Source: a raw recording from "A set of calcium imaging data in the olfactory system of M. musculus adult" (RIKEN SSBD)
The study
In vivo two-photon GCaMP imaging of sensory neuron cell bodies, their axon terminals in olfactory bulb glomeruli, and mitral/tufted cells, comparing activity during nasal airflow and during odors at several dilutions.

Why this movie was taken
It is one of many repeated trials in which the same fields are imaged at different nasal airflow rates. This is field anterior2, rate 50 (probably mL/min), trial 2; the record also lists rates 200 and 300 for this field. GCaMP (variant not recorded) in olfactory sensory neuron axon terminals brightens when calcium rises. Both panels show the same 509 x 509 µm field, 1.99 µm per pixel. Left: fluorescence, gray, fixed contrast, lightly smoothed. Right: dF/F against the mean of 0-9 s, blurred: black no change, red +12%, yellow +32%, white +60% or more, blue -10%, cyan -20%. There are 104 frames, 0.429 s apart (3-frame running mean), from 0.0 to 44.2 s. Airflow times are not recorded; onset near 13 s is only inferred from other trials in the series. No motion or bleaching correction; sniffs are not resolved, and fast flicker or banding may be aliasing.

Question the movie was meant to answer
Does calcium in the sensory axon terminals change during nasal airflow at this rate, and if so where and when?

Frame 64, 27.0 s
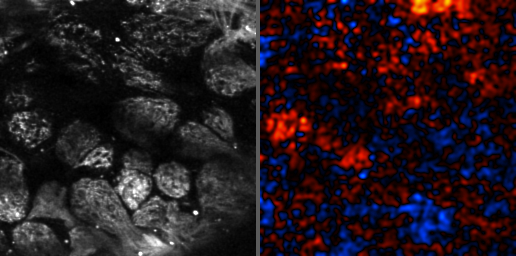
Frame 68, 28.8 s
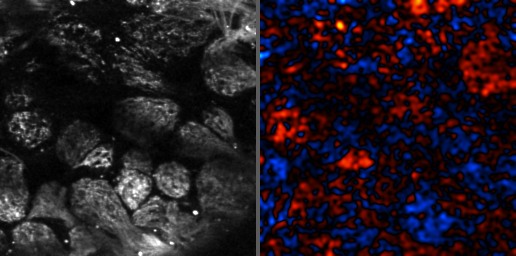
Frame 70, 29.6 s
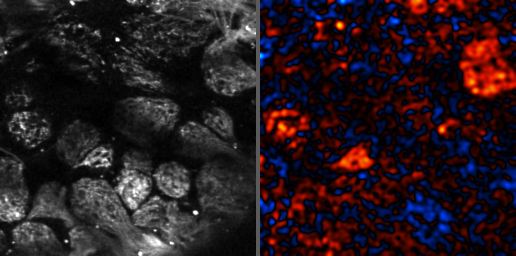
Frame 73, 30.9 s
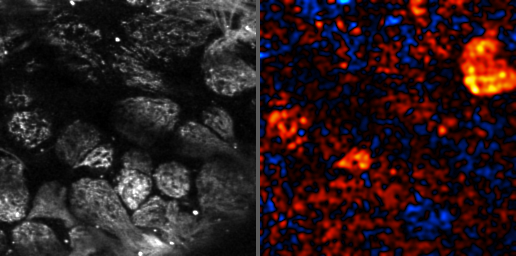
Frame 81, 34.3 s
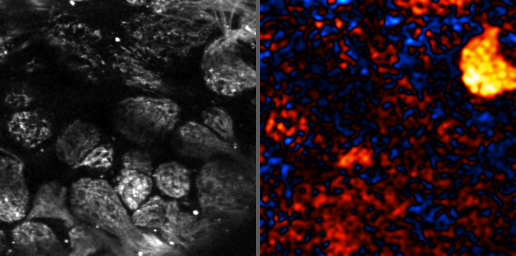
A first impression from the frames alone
A glomerulus silent during the early wave is recruited slowly, seconds after the probable end of airflow. Frames: this glomerulus ignores the 13-15 s wave. From about 27 s it brightens within a sharp border, peaks near +34% at about 36 s and is still near +24% at the end. Adjoining tissue does not follow, so a shared optical change is unlikely. Earlier notes record the same late rise in the other trials at this rate but not in the two faster-airflow trials examined. Known: glomerular calcium of this size reports presynaptic input from one receptor type. Inference: a low-flow-specific late drive, such as lingering odor that slow air fails to clear, changed breathing once the flow stops, or release from suppression. The background does not predict a response this long after the inferred stimulus.

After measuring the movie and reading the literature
One glomerulus lights up after slow airflow ends
In one imaged field, the smell-nerve endings of a single glomerulus stayed quiet during slow airflow through the nose, then brightened by about 50% over some eight seconds from about when the air response was fading; this happened in three of three slow-air trials measured and in none of three faster-air trials, and its cause is unknown.

Axons of olfactory sensory neurons sharing a receptor converge on a glomerulus, so a calcium rise filling one normally means one receptor type is driven (established knowledge). What cannot be tested comes first: there is no valve, odor or breathing log, no no-flow trial, no trial order, and one flow duration. The cause is therefore inference.

What is seen is firm. The large upper-right glomerulus does not join the 13-15 s airflow wave (-1.7%), dips slightly, then reaches +50% at 34-38 s and is still +38% at the end. It leaves its baseline at 25.7-26.2 s, a little before the first reader's 27 s, and half-rises at 30.9 s. The ring around it is flat and no comparable disc exceeds 9%. Drift is at most 0.1 pixel, nothing saturates and texture is kept. Averaging and compression could alter size and timing slightly, not create it.

It occurs in 3 of 3 rate-50 trials measured (+50 to +54%) and 0 of 3 faster trials (-0.1 to +4%). Two available trials, 50_4 and 200_2, were not opened. This is one glomerulus in one field.

The rise starts about when flow responses fade: the top glomerulus is half-fallen at 25.3-26.2 s in all six trials. So "after probable end of airflow" is supported by inference; "several seconds after" is less certain, perhaps 1-3 s.

Several measurements went against my first reading. Suppression during flow overlaps between rates when no control is subtracted, so it is weak evidence against rebound. A graded fall from 200 to 300 depends on the control. Three other bright spots change late by 9-15% in the main trial, including one that overshoots after suppression. The glomerulus dominates but is not wholly alone.

I favour a trace chemical that slow air fails to clear or dilute (about 35%), although stillness before flow does not evoke it and simple transit delay fails. An unlogged event at rate 50 (25%) and a true OFF response (20%) remain open. Restarting the same airflow is unlikely: Early and Top show no second fast onset. Rate may be confounded with session time, although 200_1, with a nearly identical baseline image, lacks the rise.

The likely source paper was not available. The nearest result I opened is post-odor OFF activity in mouse mitral/tufted glomeruli (PMC13066794). What would be new is a late sensory-axon rise after slow airflow only, and only if odor and protocol are excluded. Filtered air, no-flow trials, varied flow duration and logs would decide it.

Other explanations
1. Protocol difference or unlogged second stimulus near 25 s in rate-50 trials, about 25%. For: tight timing in 3 of 3. Against: no second fast onset in Early or Top (largest 1.3-s change after 25 s is 5-8% against 45-98% at 13-16 s in the rate-50 trials), so the same airflow was not simply restarted; an odor specific to this glomerulus is not excluded.

2. True OFF response or rebound in these axons, about 20%. For: begins about when flow responses decay; another glomerulus is suppressed during flow and overshoots, 8-15% at 50 and about 6% in faster trials after control subtraction. Against: the rise does not grow with prior suppression. But this is weak: uncorrected core suppression at 19-23.5 s overlaps between rates (-3.0 to -5.8% at 50; -4.3 to -7.6% faster), and the size of the difference depends on the control region. It argues against simple proportional rebound only.

3. Changed breathing, arousal or neuromodulation after flow, about 12%. For: slow time course; three other bright spots change modestly. Against: one glomerulus dominates; no respiration trace.

4. Spontaneous event, motion, focus, bleaching, averaging or display artefact, under 5%. Against: checks.

The rest (about 3-5%) is unspecified. Separate confound: trial order is unknown, so rate may stand for session time. 200_1 has a baseline image close to the rate-50 trials (r 0.990-0.995) yet lacks the rise, which weakens but does not exclude this.

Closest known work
NEAREST OPENED: PMC13066794 (passages read): mouse and locust post-odor OFF responses. Same: activity after stimulus end, in glomeruli different from those active during it, lasting seconds. Differs: mitral/tufted dendrites, odors, awake mice. It notes that sensory-neuron activity largely ceases after odor and that pure OFF responses are seldom seen in insect receptor neurons. What would be left as new: such a late rise in sensory axon terminals after slow airflow only, if it is not odor or protocol.
PMC3027679 (passages read): nasal flow rate reshapes rat bulb units and LFP, including with deodorized air. Same: flow dependence. Differs: cyclic flow, bulb output, no late post-flow sensory input in passages read.
PMC12506969 (passages read): mouse airflow discrimination, inhibitory interneurons; uses zero-air control against residual odor cues; no delayed OSN glomerulus in passages read.
PMC7335155 (passages read): OSN terminal imaging, odor antagonism; no post-stimulus recruitment in passages read.
PMC13116878 (passages read): basal and airflow-evoked glomerular activity; no post-flow response in passages read.
PMC4585128 (opening of abstract only, not opened): habituation after 30 s odor.
PMC6596515 (Wu 2017, airflow in the bulb): tried, not available, an important gap.

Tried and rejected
- Motion, focus, saturation, copied frames as the cause: rejected.
- Processing: the 3-frame mean blurs time by about 0.4 s and blur softens the edge by a few um; neither can create a 50% rise lasting over 10 s in one glomerulus. Gamma and offset can alter its size only. Compressed video was used, not raw data.
- Global or neuropil change: rejected.
- Same airflow restarted: no second fast onset in Early or Top.
- Simple dead-volume delay: predicts an early response at 200/300 that is not seen (arithmetic).
- Withdrawn: my first claim that suppression is clearly weakest at 50, and that the late signal is graded 50>200>300. Both depend on the control region.
- Withdrawn: "only this glomerulus changes late"; three other bright spots change by 9-15% in the main trial. It is the only strong rate-50-specific change on the difference map.
- Correlation of 200_1 with rate-50 late traces (0.91-0.93): counted against a strict absence; it reflects recovery from a dip to +4 to +8%, not a large response.

